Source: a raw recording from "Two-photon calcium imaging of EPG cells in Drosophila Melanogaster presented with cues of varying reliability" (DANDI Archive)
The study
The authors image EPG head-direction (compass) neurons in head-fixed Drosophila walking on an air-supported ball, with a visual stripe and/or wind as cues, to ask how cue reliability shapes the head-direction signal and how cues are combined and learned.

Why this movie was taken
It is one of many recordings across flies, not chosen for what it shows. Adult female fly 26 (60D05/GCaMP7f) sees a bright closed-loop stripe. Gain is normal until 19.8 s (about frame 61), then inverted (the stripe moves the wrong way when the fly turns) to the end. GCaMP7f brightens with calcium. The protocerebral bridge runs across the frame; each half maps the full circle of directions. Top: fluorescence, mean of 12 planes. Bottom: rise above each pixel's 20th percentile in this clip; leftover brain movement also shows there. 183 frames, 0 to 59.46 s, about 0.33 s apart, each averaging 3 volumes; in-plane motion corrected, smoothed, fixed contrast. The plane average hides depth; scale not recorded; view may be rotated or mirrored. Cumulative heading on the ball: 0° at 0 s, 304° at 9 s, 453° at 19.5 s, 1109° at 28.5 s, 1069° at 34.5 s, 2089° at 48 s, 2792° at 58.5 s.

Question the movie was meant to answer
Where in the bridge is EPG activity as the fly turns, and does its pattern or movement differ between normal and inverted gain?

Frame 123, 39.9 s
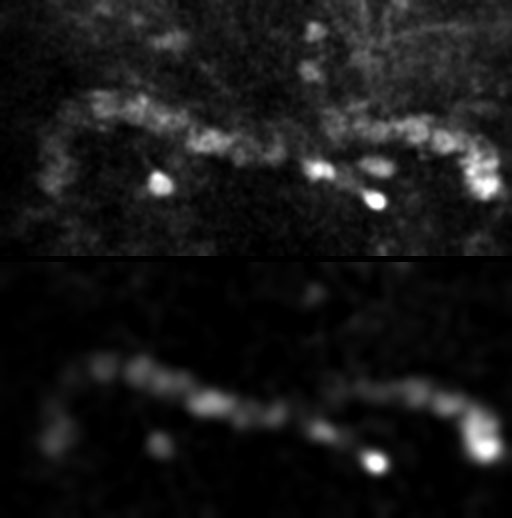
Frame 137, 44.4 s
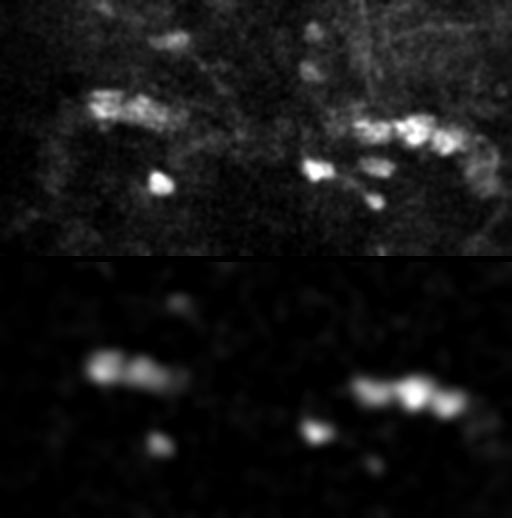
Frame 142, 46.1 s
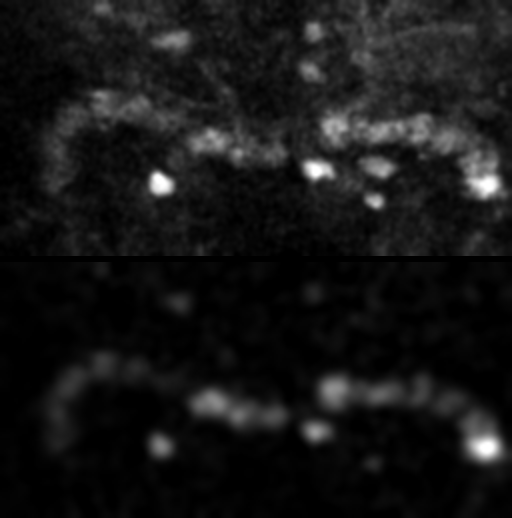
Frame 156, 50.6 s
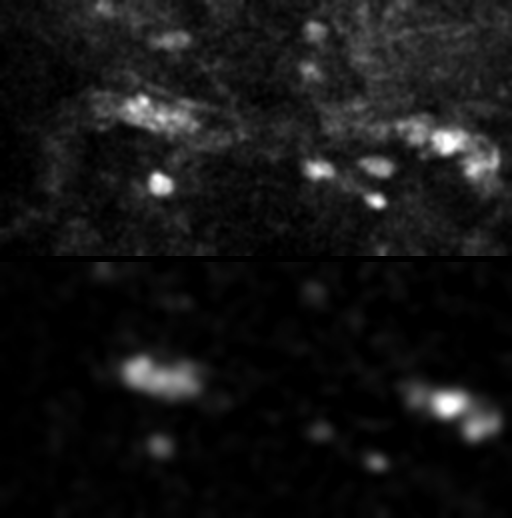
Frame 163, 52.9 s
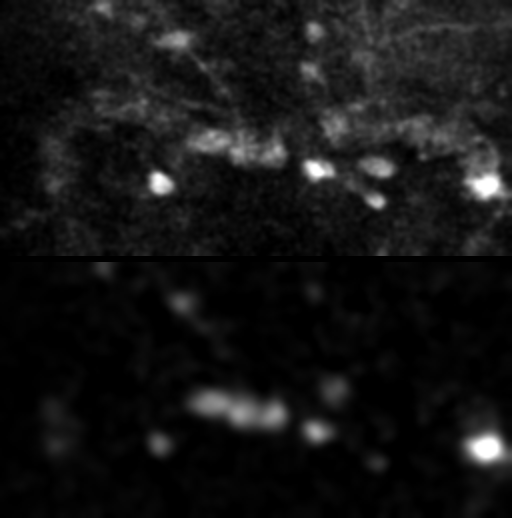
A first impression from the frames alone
One cell body switches to a sustained calcium rise that ignores the bump. Seen: this body stays near its own baseline for about the first 37 s, apart from faint hints near 22-25 s. It brightens by 37.2 s and remains clearly raised to the end, more than 20 s, while the bump circles the map and the other responsive bodies rise and fall with it. Onset falls in the long bump hold under inverted gain, as the fly enters prolonged fast turning. Inference: it could be a non-EPG neuron in the driver line carrying turning, arousal or mismatch, or an EPG cell in a long depolarized state. Slow axial drift bringing the cell better into the imaged planes is a serious alternative, since a few other off-bridge spots also rise weakly late on.

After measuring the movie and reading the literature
A cell body beside the compass brightens slowly
In one turning fly, one cell body beside the compass map brightened by about 40% and stayed brighter to the end of the clip without following the compass signal, but nearby tissue shifted slightly at the same time and the depth check that would separate the two could not be run.

The test that would decide this finding, following the body through the 12 separate planes, cannot be run on this movie. Averaging over planes could have produced the rise if the body lies at the edge of the imaged depth and moved inward. The 20th-percentile subtraction of the lower panel could not, because I measured the upper panel. A one-minute excerpt also cannot show whether such changes are common in this cell.

EPG cells carry a compass signal as a moving bump in the protocerebral bridge. Beside the fainter bridge half of fly 26, one bright cell body rose from 282 to 400 raw units around 37 s and never fell back to its earlier maximum after 40 s. Clipping makes 42% a lower bound. It was not quiet before: a climb at 19-27 s ended in a sharp fall at 28 s, no faster than falls of bump-following bodies.

The body does not simply follow the bump. Bridge activity fitted to the early part misses the late rise but predicts three other bodies. The same models miss two other spots, and a fit to the whole clip is partly successful, so the identity as a non-EPG cell stays an inference.

Calcium and movement both have support. The body brightens evenly, without changing outline, while the opposite body stays level. However, one of six neighbouring spots shifts by about half a raw pixel in step with it, and this survives choosing the best of 12 traces. The body's own fitted position covaries with its brightness, and static tissue on its side looks most different at 40-44 s. Movement models trained early predict under half of the rise. I put calcium with a movement contribution at 55% and mostly movement at 35%.

The held rise occurs in 1 of 6 movies. Of four similarly placed bodies in other flies, none shows it; one, in fly 19, brightens for about 10 s under normal gain without a link to movement. Two of two other flies switched to inverted gain show no step, which speaks against mismatch. Turning speed correlates strongly in this fly (r up to 0.81), but weakly before 36 s and in none of the four others.

The source paper, in the passages read, analyses a bridge mask and mentions no cell bodies. Walking- and turning-linked activity elsewhere in the fly brain is known from PMC10168698. What is left is one unexplained brightening, of modest interest.

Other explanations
1. Axial or local tissue movement explains most of it (about 35%). For: a neighbouring spot (314,71) is displaced about +1 display px (0.5 raw px) and tracks the brightness, r 0.83 overall and 0.80 before 36 s. This survives choosing the best of 12 displacement traces: 0 of 153 circular shifts do as well, though these shifts are not independent. The body's own fitted position also covaries with its brightness (dx -0.49, dy -0.58; dy -0.78 before 36 s). Spot (150,42) dims from 115 to 91 at 35-37 s. Static-scene PC1 correlates -0.78 with the body. Static pixels in the left half, where the body lies, match the 32-36 s image worst at 40-44 s (r 0.82; other windows 0.85-0.95); my first draft gave only the whole-frame figures (0.925-0.97). Against: the other 5 of 6 spots tested do not track it (|r| 0.42 or less). Movement models trained before 36 s predict 33 (spot) or -1 to 45 (static PCs) of 96 units. Displacement at 52-59 s (0.89) equals that at 40-43 s (0.93), but brightness differs by 51 units.
2. Turning or arousal as the cause of the calcium (about 20%). For: r 0.72, 0.78 and 0.81 for 2, 5 and 10 s filters, 0 of 153 circular shifts as large. Against: one step in one fly; r before 36 s only 0.14-0.39; 19.5-28.5 s was about as fast (70 vs 74 deg/s) without a comparable rise. In the 4 similarly placed bodies no link reaches p 0.05; fly 29 is negative (r -0.64, p 0.07).
3. Inverted-gain mismatch (<10%). Onset is 17 s after the switch; flies 17 and 23, also switched to inverted gain, show no such step (2 of 2).
4. A bump-following or slowly integrating EPG cell (about 10%). Early-trained models fail, but the whole-clip fit (R2 0.73) leaves room.
5. Clipping lowers the apparent size and cannot create the rise. Bleaching would dim, not brighten.

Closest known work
Nearest opened: PMC10168698 (passages): whole-brain light-field imaging finds activity that follows walking and turning, in regions and some candidate neurons, including a dopaminergic component with bridge and possible cell bodies. Same: activity outside the bump covaries with locomotion. Differs: other drivers, neuropil components, no gain inversion. Left as new: only this one sustained brightening of one unidentified 60D05 body.
PMC12321575 (opened in passages): same flies, driver and protocol; measures the bridge bump, no cell bodies.
PMC12214772 (abstract in search only, not opened): brain motion confounds fly two-photon fluorescence; bears on the main rival.
PMC11584021 (abstract in search only, not opened): four SpsP bridge neurons linked to sleep drive; nothing here identifies the body as one.

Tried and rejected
In-plane drift of the body as the sole cause: centroid shift too small. Local background rise: flat. Bump integration: early-trained models fail, whole-clip fit partial. Static-scene correlation as a depth gauge: not validated against a known depth shift; the left half is worst at 40-44 s, so it cannot clear movement. Local movement in fly 19 as the cause of its rise: no link. Turning speed as a general driver: not reproduced in 4 other flies. Neurite tracing: only a weak change at the root. Two spots besides the body get brighter late (UL100 fitted amplitude x1.66, up316_31 x1.28), so a wider late change is not excluded.

